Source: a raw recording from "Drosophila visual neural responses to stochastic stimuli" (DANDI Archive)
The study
The authors image neurons of the motion-detection circuit in the optic lobe of living fruit flies during visual stimulation. They alter ion channel expression in single cell types to ask how the timing of excitatory and inhibitory inputs bears on the speed tuning of the direction-selective T4 and T5 cells.

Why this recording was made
It is one of many. This female is a control with no manipulation listed (Mi1_GC6f); other flies in the collection carry RNAi against ion channels in Mi1. Mi1 neurons, excitatory medulla inputs to T4, are imaged by two-photon microscopy (930 nm) with GCaMP6f, which brightens as calcium rises. One grey panel shows fluorescence. The clip runs 0 to 59.69 s, 195 frames about 0.31 s apart, each the average of 4 raw frames (3259-4038 of 11577, so not the session's start), which blurs faster changes. Times assume 13 Hz; the series header's 3 Hz is taken to be an error. Frames appear already motion-corrected, possibly leaving black margins or jumps; they are lightly smoothed, with fixed contrast and no bleaching correction. Scale and orientation are not recorded. What was shown during the clip is not stored; horizontal stripes or uniform background flicker are probably stray stimulus light. The excerpt was not chosen for its content and may be uneventful.

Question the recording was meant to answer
How does calcium in unmanipulated Mi1 neurons vary over time during visual stimulation, for comparison with flies whose Mi1 ion channels are altered?

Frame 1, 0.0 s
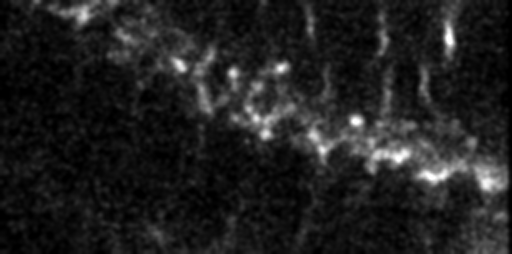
Mi1 neurons relay brightness increases to the motion circuit, and each one serves a single column of the medulla, so the population forms a map of visual space. From other work, light reduces glutamate release from lamina neuron L1. This relieves inhibition, and Mi1 depolarizes, largely in a graded way. Glutamate-gated chloride channels are needed for the response, but losing them in Mi1 alone does not abolish it and GABA receptors also contribute, so the sign change is not made at one synapse only [PMC6845231]. Calcium then enters and drives acetylcholine release onto T4 dendrites in layer M10. The channels in Mi1's membrane help set how fast that signal rises and decays, so this unmanipulated fly gives the baseline timing for comparison with the knockdowns.

Here, roughly parallel neurites, probably Mi1 axon shafts in neighbouring columns, run toward an oblique band of branched, knobbly arbors that crosses the columns, as a layer of synaptic arbors should. Mi1 arborizes in M1, M5 and M9–10. The faint processes continuing beyond the band could mean it is not the deepest layer, but without a recorded orientation I can't assign it. The shafts look interrupted, probably because they leave the thin optical plane.

GCaMP6f is brightest in scattered varicosities and dim in most shafts. One frame can't separate raised calcium from more indicator or thicker processes, so whether these cells are responding must come from changes over time.

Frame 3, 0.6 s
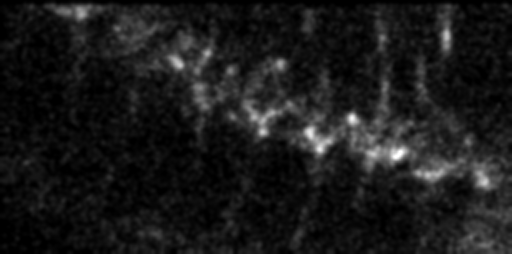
The Mi1 arbors at one end of the band may be losing calcium, but this interval can't establish it. The varicosities hold or brighten slightly over the first 0.3 s, then dim within one frame step. The two arbors at that end and the brightest shaft above them lose a little over a third of their signal, while arbors nearer the middle of the band lose roughly a tenth to a quarter. An unequal drop is what columns would show if L1's inhibition of Mi1 resumed in some of them, and GCaMP6f can decay on roughly this timescale.

However, the dark tissue beyond the band also loses about a quarter of its faint signal, so part of the drop is common to the whole field and says nothing specific about Mi1. The brain probably also shifted in depth: one shaft that looked broken now runs almost unbroken to the band, another fades, and thin processes beyond the band become easier to follow. The joined shaft supports the earlier reading that the gaps come from the optical plane, and the processes beyond the band strengthen the case that this is not the deepest layer.

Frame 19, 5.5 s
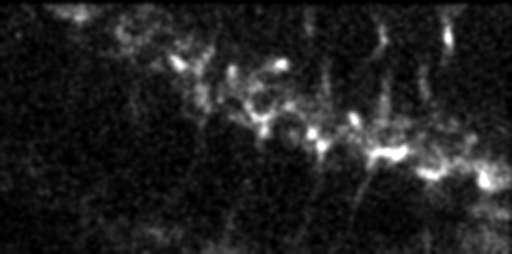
Mi1 neurons in the end columns probably raise their calcium at the end of this interval, on top of a brightness jump that involves the whole field. The arbors first reach their lowest level at 0.9 s, recover by 1.5 to 1.8 s, sink again to lows at 4.0 and 5.2 s, and at 5.5 s roughly double in one frame step. The two end arbors and the brightest shaft gain most, about 100 to 140%. The ring-shaped arbor at the far end gains only about 20%.

The tissue beyond the band also rises, by about 40%. Its absolute gain is far too small for light simply added to the image to explain the arbors, but it shows that something common to every structure contributes. Scaling of the whole image, or scattered light from unseen Mi1 arbors, could do this. What exceeds the common change is the better candidate for calcium: a brightness increase in those columns would quiet L1's glutamate release and depolarize Mi1 there. A change in behavioral state is also possible, and the stimulus isn't known.

The shaft that had looked joined breaks up again, and fine loops and a process beyond the band sharpen at 5.5 s, so focus also plays a part.

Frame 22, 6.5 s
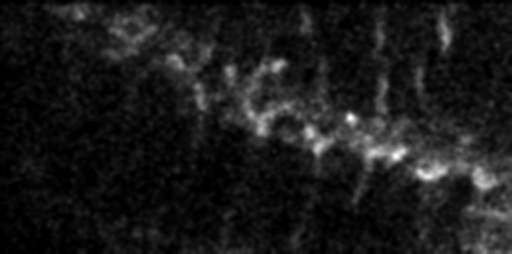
Mi1 neurons in the end columns keep part of the gain made at 5.5 s, while arbors in the middle of the band return close to their average. The end arbor's neighbour is still about 80% brighter at 6.5 s than in the 1.5 s before the rise, and the brightest shaft about 40% brighter, whereas the flat arbor has lost most of its gain. If this is calcium, drive to Mi1 persists in some columns and not in others, as a lasting luminance increase over part of visual space would produce through L1. A transient followed by a lower plateau is also how Mi1 answers a prolonged light step in other flies [PMC6845231].

The path down is not smooth: many arbors dim by 5.8 s, hold or recover at 6.2 s and dim again by 6.5 s. The dark tissue dims with them in the last step, so that step cannot be credited to Mi1. The compact bright spot in the end arbor opens into a ring, and a process beyond the band fades and then reappears, which points to a shifting focal plane.

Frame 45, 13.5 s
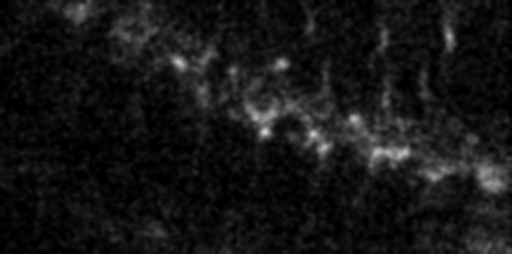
Mi1 neurons in the end columns probably stay raised until about 10.5 s and then drop to a low level, while middle columns hardly change. The end arbor and the brightest shaft dip at 7.7 s, peak near 9.2 s and then fall across 10.8 to 11.4 s. Comparing the second before with the second after, the shaft loses about half its signal, the end arbor a little over a third and its neighbour about a quarter. The flat arbor and the compact varicosity pair beside it lose less than a tenth. At 12.0 to 12.3 s those middle arbors even brighten while the end columns are at their dimmest. By 13.5 s the middle arbors have fallen and the end arbor and shaft have partly recovered.

Each Mi1 samples its own point in visual space, so loss of light in part of the scene could restore L1's inhibition in some columns only, whereas a change in behavioral state should affect them more alike. The end columns had risen at 5.5 s, so they were raised for about 5 s.

Focus remains a rival: at 9.8 s the arbors look diffuse while several shafts stay distinct, and the end arbor changes shape as well as brightness.

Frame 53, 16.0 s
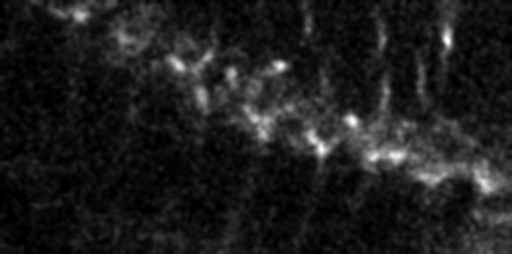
Mi1 neurons in the end columns probably begin to regain calcium as this interval ends, against a background of brief swings that the whole field shares. The brightest shaft doubles between 15.7 and 16.0 s and the end arbors also rise by 16.0 s, about 10 s after their rise at 5.5 s. Drive to the same columns may therefore be returning at a regular interval, as an alternating stimulus could arrange, though two rises are too few to tell.

Arbors in the middle and at the end of the band brighten at 13.8 s, dim at 14.2 s, brighten at 14.5 s, dim at 14.8 s, rebrighten at 15.1 s, dim by 15.7 s and brighten once more at 16.0 s. GCaMP6f could follow part of this, but nearly every structure takes part: the arbors, the shafts, the process beside the end arbor and often the dark tissue beyond the band. Swings of this kind cannot be taken as Mi1 activity. That process brightens and dims with the end arbor, so its appearance is not an independent sign of focal position.

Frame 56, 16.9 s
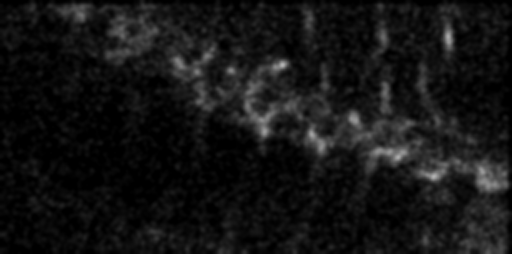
Mi1 arbors dim after the 16.0 s high point, but this fall is not clearly a loss of calcium. Many varicosities dim slightly by 16.3 s, more by 16.6 s, and are dimmest at 16.9 s. The brightest shaft also ends dimmer, and the end arbor holds through 16.6 s before dropping. The faint signal from dark tissue beyond the band falls at least as far in proportion by 16.9 s, so much of the change is common to the whole field rather than particular to Mi1.

Against that common fall, the end arbor and the shaft above it lose less than the flat arbor and the compact pair. The end columns therefore probably keep their advantage over the middle ones, as they would if drive to them had just been renewed.

Focus also moves: as the rest dims, one arbor in the middle of the band opens into a clear loop, and a neighbouring arbor shows a process continuing beyond the band by 16.9 s. That connected process adds support for the band not being Mi1's deepest arbor layer.

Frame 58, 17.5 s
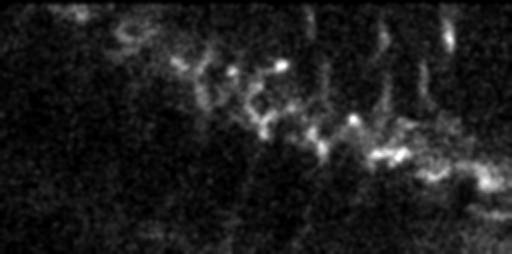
Mi1 arbors regain their brightness within about 0.6 s, so the fall to 16.9 s was a brief dip. The recovery starts unevenly. At 17.2 s the brightest shaft, the varicosity atop the middle loop and the arbors toward the band's far end brighten, while the flat arbor and the compact pair stay dim. By 17.5 s almost every arbor has brightened, including the end arbor, and the dark tissue has gained about a third.

The last step is shared by the whole field and so is weak evidence for calcium. The uneven start could reflect columns driven at different times, because each Mi1 samples its own part of the scene. A slight tilt of the brain could do the same, since the structures that recover late lie together. The process beside the end arbor reappears at 17.5 s as that arbor brightens, so it adds nothing independent about focus. The middle loop does change shape, which means the plane moved too.

The end arbors and the brightest shaft are again above their average here, as they were at 16.0 s, so the raised state in those columns probably continues.

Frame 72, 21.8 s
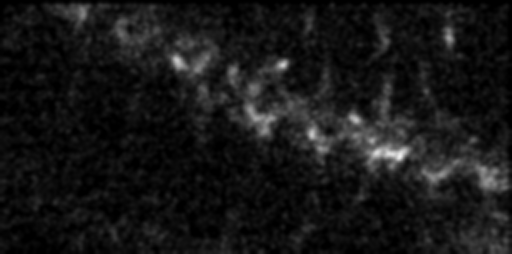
Mi1 neurons in the end columns probably stay raised until about 20.5 s and then lose calcium, while middle columns hold. The whole field peaks sharply at 18.5 s, one of the brightest frames so far, and again at 19.7 s; both peaks include the dark tissue, so they are not specific to Mi1. Beneath them, the end arbors and the brightest shaft stay high from 17.5 to 20.3 s and then sink. By 21.2 to 21.8 s the shaft is about 40% and the end arbors about 30% below their level around 20 s. The flat arbor and the V-shaped arbor toward the band's other end barely change.

Drive therefore waned in some columns but not others, as local differences in luminance reaching Mi1 through L1 could produce. A uniform change in behavioral state fits less well. This resembles the drop near 10.8 s, about 10 s earlier and in the same columns. A tilt of the brain out of the plane would favor one end, but the varicosity atop the middle loop and the ring at the far end also dim while the V-shaped arbor between them does not, so a simple tilt is less likely.

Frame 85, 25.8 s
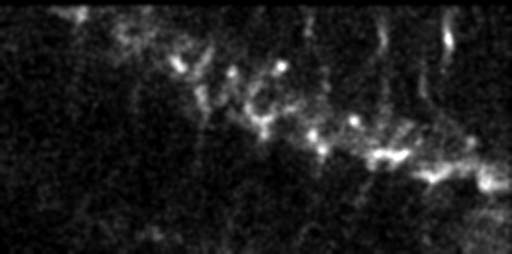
Mi1 neurons in the end columns probably undergo a fast calcium rise at the end of this interval, their third at roughly 10 s spacing, after 5.5 and 16.0 s. Until then these columns stay low, with brief recoveries at 22.2 and 23.4 s and dips at 24.0 and 25.2 s, while the flat arbor is near its average and the V-shaped arbor brightens between 24.3 and 25.5 s. From 25.2 s to 25.8 s the brightest shaft doubles and the end arbors gain about three quarters or more.

The flat arbor, the middle loop and the dark tissue also brighten at 25.8 s, so part of that step is common to the whole field. The excess is in the end columns. Return at such a steady interval is hard to explain by spontaneous state changes and suggests an alternating visual stimulus: luminance rising over those columns would quiet L1's glutamate release and depolarize Mi1. What was shown isn't recorded, so this remains an inference.

Sharper focus, or less movement within the averaged frame, could add to the step, because the loop and fine branches become crisp too.

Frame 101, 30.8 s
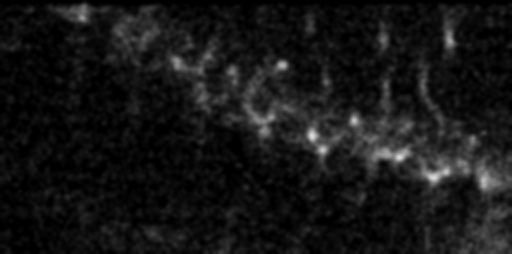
Mi1 neurons in the end columns probably hold raised calcium for about 5 s after 25.8 s and then lose it abruptly. Most arbors dip at 26.8 and 27.4 s, but the end arbors and the brightest shaft remain above their average throughout and are strong again from 28.6 s, with the end arbors and the curved shaft above them brightest at about 29.8 to 30.2 s. At 30.8 s the end arbors and brightest shaft drop by roughly 30 to 45% in one frame step. A sustained rise with an abrupt end is what graded cells would show to a lasting luminance increase through L1 that is then removed.

The flat arbor, the middle loop and the dark tissue also dim by about a quarter to a third in that step, so not all of it is Mi1's. Similar falls in the end columns came near 0.6, 10.8 and 20.9 s, again about 10 s apart. Because the arbors nearly regain their earlier brightness before the fall, bleaching can't explain it.

Focus still matters: the curved shaft above the end arbors becomes traceable farther toward the band as the arbors dim.

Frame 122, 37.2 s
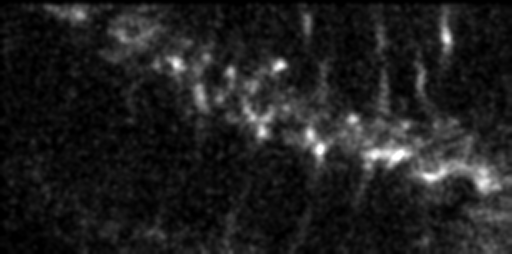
Mi1 neurons in the end columns probably spend about 4 to 5 s at low calcium and then start to recover, the shafts before the arbors. The brightest shaft is at its dimmest from 33.5 to 34.5 s, at about half its average, when the end arbor's neighbour is also near its lowest; the V-shaped arbor and the middle loop fall less. The shaft and the curved shaft beside it brighten from about 35.4 s and are near or above average by 36.3 s. At 36.0 s the whole field, including the dark tissue, falls to its dimmest yet for one frame, which is not specific to Mi1.

At 37.2 s most arbors jump together, the end arbor and flat arbor by nearly half and the neighbour by 60%. The dark tissue gains only about 15%, so this step stands out better from the common fluctuation. A luminance increase acting through L1 could drive the recovery, and it again comes about 10 s after the last one. The return to strong signal argues that bleaching doesn't explain the quiet stretch.

Focus probably adds to it: the end arbors join into a continuous bright strand, several processes emerge beyond the band, and the middle loop breaks into beads.

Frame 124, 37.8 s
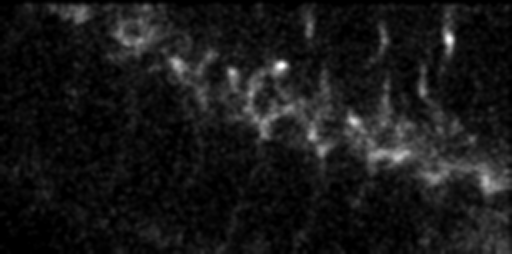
Mi1 arbors lose within 0.6 s most of what they gained at 37.2 s, so that peak lasted about one frame. The end arbors, the flat arbor and the compact varicosity pair beside it are back at about their 36.9 s level by 37.8 s. The end arbors' continuous strand becomes diffuse, and the neighbour falls fastest, by 37.5 s. A brief drive to these columns, as from a short luminance change acting through L1, could produce this, and GCaMP6f can decay over 0.6 s.

The fall is not universal. The varicosity at the top of the middle loop and the ring toward the band's other end stay bright. The brightest shaft dips at 37.5 s but is still above its average at 37.8 s, as is the curved shaft beside it. So the end columns' shafts stay raised while their arbors dim, which could mean that the underlying drive continues and the arbor peak was partly something else. Focus is the likely contributor: the beaded middle loop rejoins into a nearly closed outline, the ring sharpens, and the process beyond the flat arbor fades.

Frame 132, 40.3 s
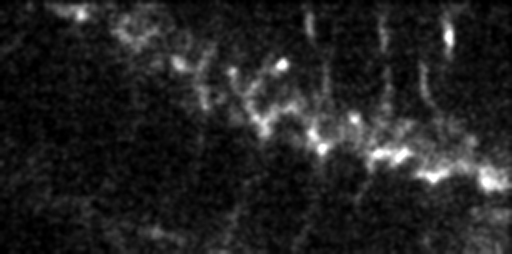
Mi1 neurons in the end columns probably remain in a raised state through most of this interval, with the shafts showing it best. The brightest shaft and the curved shaft beside it stay above average from 38.2 s and peak with much of the field at 39.1 s. The flat arbor and end arbors brighten by 38.2 s, so the fall to 37.8 s did not simply continue. At 39.7 to 40.0 s most arbors are at their dimmest while these shafts stay near or above average.

Within one frame step, at 40.3 s, the flat arbor, both end arbors, the varicosity atop the middle loop and the shafts then brighten together. The end arbor's neighbour more than doubles and the ring at the band's other end gains about 20%. The dark tissue rises by more than half as well, so this jump is largely common to the whole field and is weak evidence for a burst of Mi1 drive. A luminance increase through L1 could recruit graded cells this quickly, but it should not lift dark tissue by so large a fraction, unless that faint signal is itself scattered from Mi1. A tilted plane could explain why the ring gains less.

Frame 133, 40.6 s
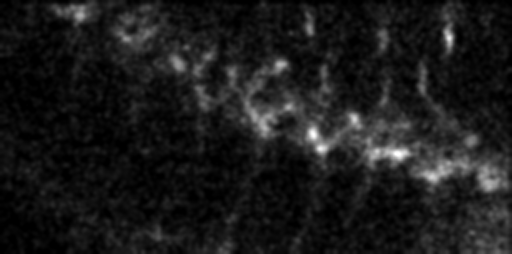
Mi1 arbors lose much of the brightness gained at 40.3 s, again in a step shared across the field. Within this single frame the end arbors dim by roughly a quarter to a third, the flat arbor by a quarter, the varicosity atop the middle loop and the brightest shaft by more than a third, and the ring toward the band's other end by about a quarter although it had gained little. The dark tissue also loses about a quarter. The losses therefore do not match the gains column by column, and most of the step is common to everything in view.

Something real may still lie underneath. The end columns lost signal near 20.9 and 30.8 s, so a loss around now would keep the 10 s spacing, as if luminance over those columns falls and restores L1's inhibition. One frame can't show that.

Focus contributes too: the end arbor opens into a ring, a strand now links the compact varicosity pair to the varicosity above it, and the process beyond the flat arbor can be followed farther.

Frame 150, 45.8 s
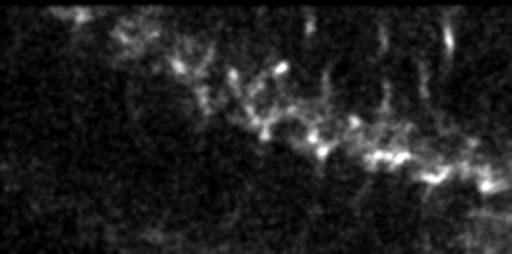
Mi1 columns now diverge: the middle ones are strongly bright while the end columns' shafts stay low, and the end columns rise again as the interval closes. From 41.2 to 45.5 s the compact varicosity pair averages about a fifth above its mean and the flat arbor about a tenth, whereas the brightest shaft averages more than a tenth below and falls to about 60% at 45.2 s. The end arbors fluctuate around their average, so they are not as low as in earlier quiet stretches. At 45.8 s both end arbors and the brightest shaft brighten, the shaft by about three quarters. This is about 10 s after the recovery that began near 35.4 to 36.3 s.

Luminance alternating over the end columns, acting through L1, could produce this return, while the middle columns follow something else or see another part of the scene. The dark tissue also brightens by about a third at 45.8 s, so part of that step is common to the field.

A fine process beyond the end arbor's neighbour is visible at both 42.5 and 45.8 s, yet that arbor is much brighter at the latter. The middle loop, clear at 44.9 s, breaks up by 45.8 s, so the plane also moved.

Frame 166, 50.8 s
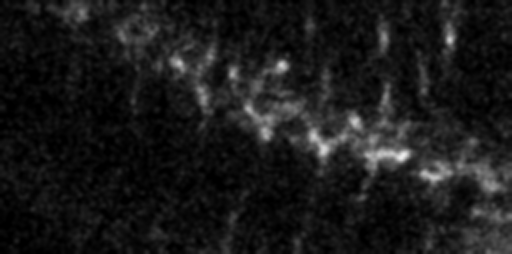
Mi1 neurons in most columns probably hold high calcium for about 4 to 5 s, then the end columns lose it by 50.8 s. Both end arbors and the brightest shaft average roughly a quarter above their mean from 45.8 to 50.2 s, and this time the middle columns are high as well. Brief dips at 48.0 and 49.5 s involve nearly every structure, so they are not specific to Mi1. At 50.5 and 50.8 s the end arbor falls to about three quarters of its average and the brightest shaft below average, while the flat arbor returns only to about its mean.

A drop in luminance restoring L1's inhibition over the end columns could produce this, and it comes about 10 s after the fall near 40.6 s and 20 s after the one at 30.8 s. Again the raised state lasted about half of that cycle.

Focus contributes: the end arbor's neighbour opens into a ring, and thin processes emerge beyond the ring, V-shaped and flat arbors at 50.8 s. If these are Mi1 neurites, several columns continue past this band, strengthening the case that it is not the deepest layer. M5, with shafts on both sides, would fit, but so would M1 with cell-body fibers on one side.

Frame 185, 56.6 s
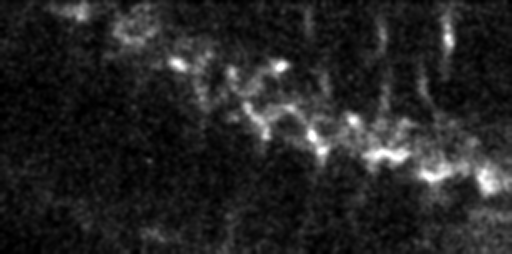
Mi1 neurons in the end columns probably spend about 5 s low and rise again from 55.7 s, while middle columns follow their own course. A peak at 52.6 s is shared by most arbors. By 53.5 s the end arbors have fallen to about 60% of their average, but one varicosity of the compact pair and the V-shaped arbor are still slightly above theirs. Almost everything is weak at 54.8 s. At 55.7 to 56.3 s the end arbors and the varicosity above the flat arbor recover to about average or above, while the compact pair stays at about two thirds. At 56.6 s every arbor and the dark tissue jump together.

Recovery in the end columns before the middle ones is what local drive would give, as when luminance rises over part of the scene and L1's inhibition of those Mi1 cells is relieved. It comes about 10 s after the rise at 45.8 s. The final jump is largely common to the field and adds little.

Focus still contributes: the processes seen beyond the V-shaped and flat arbors at 50.8 s have faded by 56.6 s. Arbors this bright so late argue against substantial bleaching.

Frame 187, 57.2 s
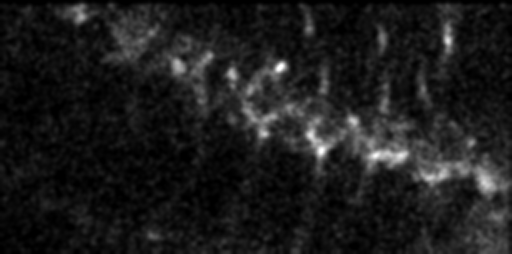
Mi1 arbors dim straight after the 56.6 s high point, but the fall mostly affects the whole field. By 57.2 s the end arbor and its neighbour have lost about 30%, the varicosity above the flat arbor about as much, the flat arbor, ring and varicosity atop the middle loop about 20%, and the dark tissue about 30%. Waning drive to Mi1, as when L1's glutamate inhibition returns, should not dim dark tissue by the same fraction, unless that faint signal is itself scattered from Mi1.

The end columns stay well above the low level they had at 54.8 s, so the raised state that began at 55.7 s probably continues beneath this step. The two end arbors fall over two frames, while the flat arbor loses slightly less, which leaves room for small differences between columns.

Focus contributes too: the middle loop opens, the crisp arch beside it breaks up, the ring at the band's far end becomes diffuse, and a thin process beyond the flat arbor emerges at 56.9 s, then fades.

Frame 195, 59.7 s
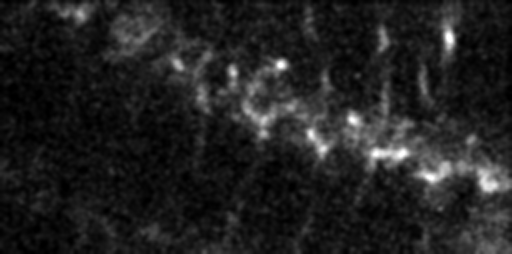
Mi1 neurons in the end columns probably stay at raised calcium to the end of the clip, while middle columns dip and recover. The neighbour of the end arbor rises by 57.5 s and both end arbors stay above average throughout. The brightest shaft climbs to about 1.5 times its average by 59.1 to 59.7 s. The compact pair instead falls to about three quarters of its average at 58.5 s and recovers only by 59.4 s, and the flat arbor shows a shallower dip. Neighbouring columns are therefore not in step, as expected if luminance acting through L1 differs across the scene.

Thin processes beyond the band emerge from 58.5 s, so some movement in depth continues. Strong signal in the last frame again argues against substantial bleaching.

Over the minute, the end columns alternate between about 5 s raised and about 5 s lowered, a cycle near 10 s that repeats six times. That regularity is best explained by an alternating stimulus. Without the stimulus record, however, its content, the polarity of the response and any latency can't be measured here.

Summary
Mi1 neurons carry brightness-increase signals through medulla columns to T4. From other work, light reduces L1's glutamate release, which relieves inhibition of Mi1, with GABA receptors also contributing [PMC6845231]; graded depolarization then admits calcium and drives acetylcholine release. Here, neurites probably belonging to neighbouring Mi1 columns enter a band of varicose arbors, where GCaMP6f is brightest.

The end columns, meaning two arbors and the shafts above them, alternated between about 5 s raised and 5 s lowered. They rose near 5.5, 16.0, 25.8, 36, 45.8 and 55.7 s and fell near 0.6, 10.8, 20.9, 30.8, 40.6 and 50.8 s, a cycle close to 10 s. The arbors averaged about 25 to 33% brighter in the raised half and the shafts about 45 to 50%. The flat, paired and V-shaped arbors changed by 7% or less. Superimposed were one-frame swings, for example at 5.5, 18.5, 36.0, 40.3, 49.8 and 56.6 s, in which arbors, shafts and dark tissue brightened or dimmed by similar fractions. Strong signal at 59.7 s argues against substantial bleaching.

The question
The movie answers the question partly. Unmanipulated Mi1 calcium probably follows a slow, regular drive in some columns and not others. The best explanation is an alternating stimulus reaching only part of the imaged map. Mi1 answers 5 s light flashes with a transient and a plateau in other flies [PMC6845231], so the raised half may be the bright half, but no stimulus record confirms it. A similar cycle near 10 s appears clearly in one other control fly and in parts of the others. Arbor outlines hardly differ between raised and lowered halves, and the columns involved are not simply those on one side, so focus or tilt alone is unlikely. The one-frame swings are the weakest evidence: they scale the whole field, so they may reflect illumination, movement or scattered light rather than each column's calcium. Response latency and true rise and decay still need stimulus times, and the effect of altered channels needs the knockdown flies.

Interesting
1. Thin processes continue beyond the band from several arbors and persist when the whole minute is averaged. If they are Mi1 neurites, the band is not the deepest arbor layer and may be M5 or M1. Confidence is high that they continue, low on which layer. A volume stack with a layer marker would test this.

2. Neighbouring columns differ sharply: the end columns follow the 10 s cycle and the flat arbor beside them hardly does. The stimulus may cover only part of the visual field, or those cells may respond less. Confidence is high for the difference and low for the cause. Mapping each column's receptive field would separate these.

3. Several arbors form loops or rings (30.8, 40.6 s), perhaps wrapping other neurites; in the larval medulla, Mi1 growth cones surround those of R8 and R7 as a column core [PMC12346307]. Confidence is moderate for the shape and low for the wrapping, since optical sections through branches can mimic rings. Sparse labelling with markers for column partners, or matching to connectome reconstructions, would test it.

